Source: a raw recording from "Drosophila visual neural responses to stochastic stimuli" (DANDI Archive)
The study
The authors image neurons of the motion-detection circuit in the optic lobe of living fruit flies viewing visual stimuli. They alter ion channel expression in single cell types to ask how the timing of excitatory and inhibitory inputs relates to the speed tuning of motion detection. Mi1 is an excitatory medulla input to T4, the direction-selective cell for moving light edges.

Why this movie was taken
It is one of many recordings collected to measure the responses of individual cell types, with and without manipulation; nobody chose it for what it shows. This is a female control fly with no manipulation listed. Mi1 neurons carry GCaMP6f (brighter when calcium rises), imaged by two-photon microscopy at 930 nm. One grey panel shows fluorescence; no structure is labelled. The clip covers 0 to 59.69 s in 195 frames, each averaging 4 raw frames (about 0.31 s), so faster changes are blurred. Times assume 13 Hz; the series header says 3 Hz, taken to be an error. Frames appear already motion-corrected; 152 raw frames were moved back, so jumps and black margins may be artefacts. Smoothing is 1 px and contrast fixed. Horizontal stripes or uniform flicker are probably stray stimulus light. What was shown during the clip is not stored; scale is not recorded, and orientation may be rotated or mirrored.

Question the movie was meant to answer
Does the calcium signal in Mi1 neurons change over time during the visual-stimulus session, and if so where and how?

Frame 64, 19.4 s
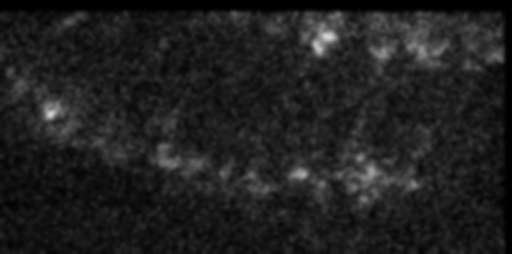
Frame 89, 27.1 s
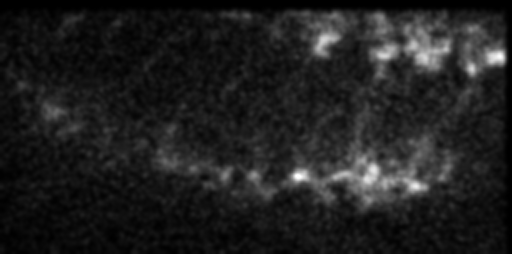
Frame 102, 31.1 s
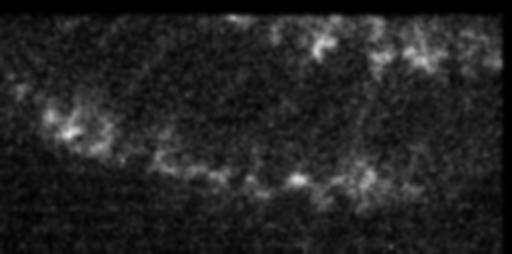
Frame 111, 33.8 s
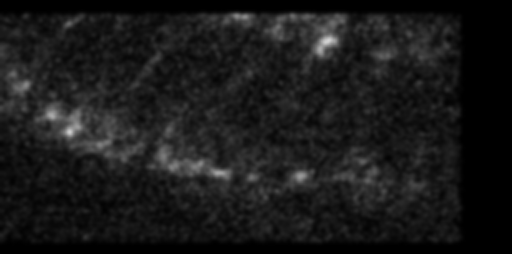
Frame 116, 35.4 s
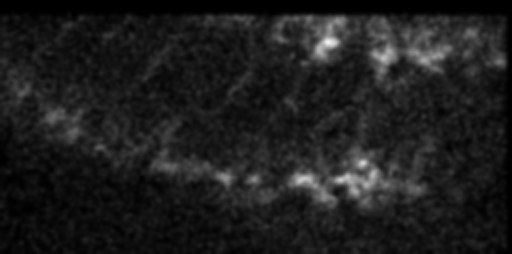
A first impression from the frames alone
One activation sweeps across the columns in spatial order over about 7 s. Read together, the notes give a retinotopic sequence. The outermost arbor and its terminals flare at 25.8 s and the neighbouring M5 arbor gains by 27.1 s. The lone and middle terminals rise briefly at 29.5 s, several far terminals switch on at 30.5 to 31.1 s, and the very end of the row peaks near 33.2 s. The group also switches off in order, the outermost column first (28.3 s) and the inner columns at 29.2 to 32.0 s. First on, first off fits a slowly moving or expanding bright region crossing the receptive fields. A slow wave within the circuit, or chance overlap of independent local changes, would also be possible. The notes treat these steps separately and only briefly suggest a moving pattern.

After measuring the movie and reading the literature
Fly visual columns alternate on a ten-second clock
What looked like one wave crossing a fly's visual columns is mostly two neighbouring groups of cells brightening in turn every ten seconds, the same period as stray light that probably marks the stimulus, although one group did light up in spatial order within this cycle.

Mi1 cells carry light-increment signals column by column to T4. The first reader saw activity start at one end of the row and end at the other about 7 s later, and proposed a travelling activation.

The result most favourable to that idea comes first. In this cycle the six terminals of the right block peaked in spatial order, outermost first, beyond what two synchronous blocks with the real noise produce (rho -0.97, p 0.005 or less in three windows). Their centroids span only about 0.9 s. The same order is borderline in one of three other cycles and absent in two. These tests are uncorrected, so a local moving feature or chance remains possible.

The whole-row sweep is not supported. The overall order (rho -0.69) is what an alternation between two blocks would give (median -0.77, p 0.80), the left block shows no significant order, and terminals E-G peak in the previous cycle. My first null result used a poorly chosen window and is withdrawn. Averaged over the clip, lags within each block are under one frame. The boundary runs along the axons, so M5 arbor, axon and terminal change together.

The event is one of about six alternations. Their period, 10.0 s on the right and 9.9 s on the left, matches stripes of stray light shared by separate tissue-free pixels (9.95 s here; 10.05 s in 4 of 5 other movies). The left block is brighter in stripe-on in 6 of 6 cycles; the right is dimmer in 4 of 6 without a lag, 5 of 6 with 0.6 s and 6 of 6 with 1.2 s. Six cycles cannot establish phase locking on their own: other phases give high counts too. Stimulus locking is therefore likely, not shown; that stripe-on means flicker is inference.

In 1 of 4 other movies with a usable clock there is a clear opposite-sign group (22 of 102 ROIs); in 3 there is none above control. Receptive fields on different parts of the screen, or beyond it, are the simplest cause, as suggested for Tm9 (PMC8371135). Surround inhibition is an alternative (PMC13211874). Both are untested.

Data handling: four raw frames were averaged, so order finer than 0.3 s is lost; this cannot create 10 s alternation. Registration can contribute: frames with a lost right margin fall mainly in left-bright phases, and without them antiphase drops from -0.48 to -0.28 while most left terminals keep their sign. This single plane cannot exclude tilt, and the 60 s excerpt limits the count. The source paper was not readable. What remains is a mostly ordinary, probably stimulus-driven response.

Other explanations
(a) Bright region moving or expanding over the receptive fields (the first reader's). For: spatial order inside the right block in this cycle. Against: whole-row order is no more than two blocks give; left-block order is not significant; the order does not repeat reliably. About 12% as the account of the whole row; a local moving feature inside the right block is not excluded.
(b) Slow intrinsic wave: same order evidence, but the 10 s period matches the stray-light clock. About 3%.
(c) Axial tilt bringing each side into focus in turn. Against: at most 1 px displacement, boundary along axons, F/G dominate at 11-15 s but C/D at 31-35 s. Not testable without a structural channel; about 8%.
(d) Registration artefact alone: antiphase weakens to -0.28 without margin frames, but left terminals stay up in 4 to 6 of 6 cycles (B 4, F and H 5, A, C, D, E, G 6). About 4%.
(e) Chance overlap: odd/even r 0.97 and wrong-period counts (0-5 of 102 up) argue against. About 3%. For the right-block order in one cycle, chance after several tests remains possible.
Off-screen receptive fields and lateral inhibition are variants of the best explanation and cannot be separated.

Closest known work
Nearest: PMC8371135 (opened). A few Tm9 cells decrease to full-field OFF, likely because their receptive fields lie outside the screen. Same: a minority of cells with opposite sign, attributed to position. Differs: Tm9, flashes; no contiguous block or alternation in the passages read. What is left as new: such groups as contiguous Mi1 columns, in 2 of 5 movies with a usable clock.
PMC13211874 (opened): Mi1 with GCaMP6f; ON flash gives transient then plateau; noise gives fast ON and slow OFF subfields; discussion cites inhibitory centre-surround in medulla neurons. No opposite-sign groups in the passages read.
PMC11450186 (opened): Tm1/Tm9 with noise and uniform intervals; similar design only.
PMC10103069 (opened): retinal muscle movements shift receptive fields; a possible influence, not tested.
PMC9474608 (source): could not be opened.

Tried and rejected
First sweep test: window contained neighbouring cycles; replaced by tests against two-block simulations. Circular-shift nulls of stripe against activity: indecisive because both are periodic. Simple stripe variability: replaced by covariance of disjoint dark pixels. Wrong-period control passes, but in other movies it also gave some counts (24 of 102 down in rec_15982570, 3 up in rec_15983343). Wrong-phase control does not single out the stripe phase. The a check count of ROIs lower in every on-phase is only 1 of 102 in the main movie (0.6 s lag); background-subtracted it is 0, 4 and 40 at lags 0, 0.6 and 1.2 s. Mean background has only 4% of power at 10 s. B50 was left out of the left average; putting it back changes little. Ten searches found no report of such a sweep or alternation.

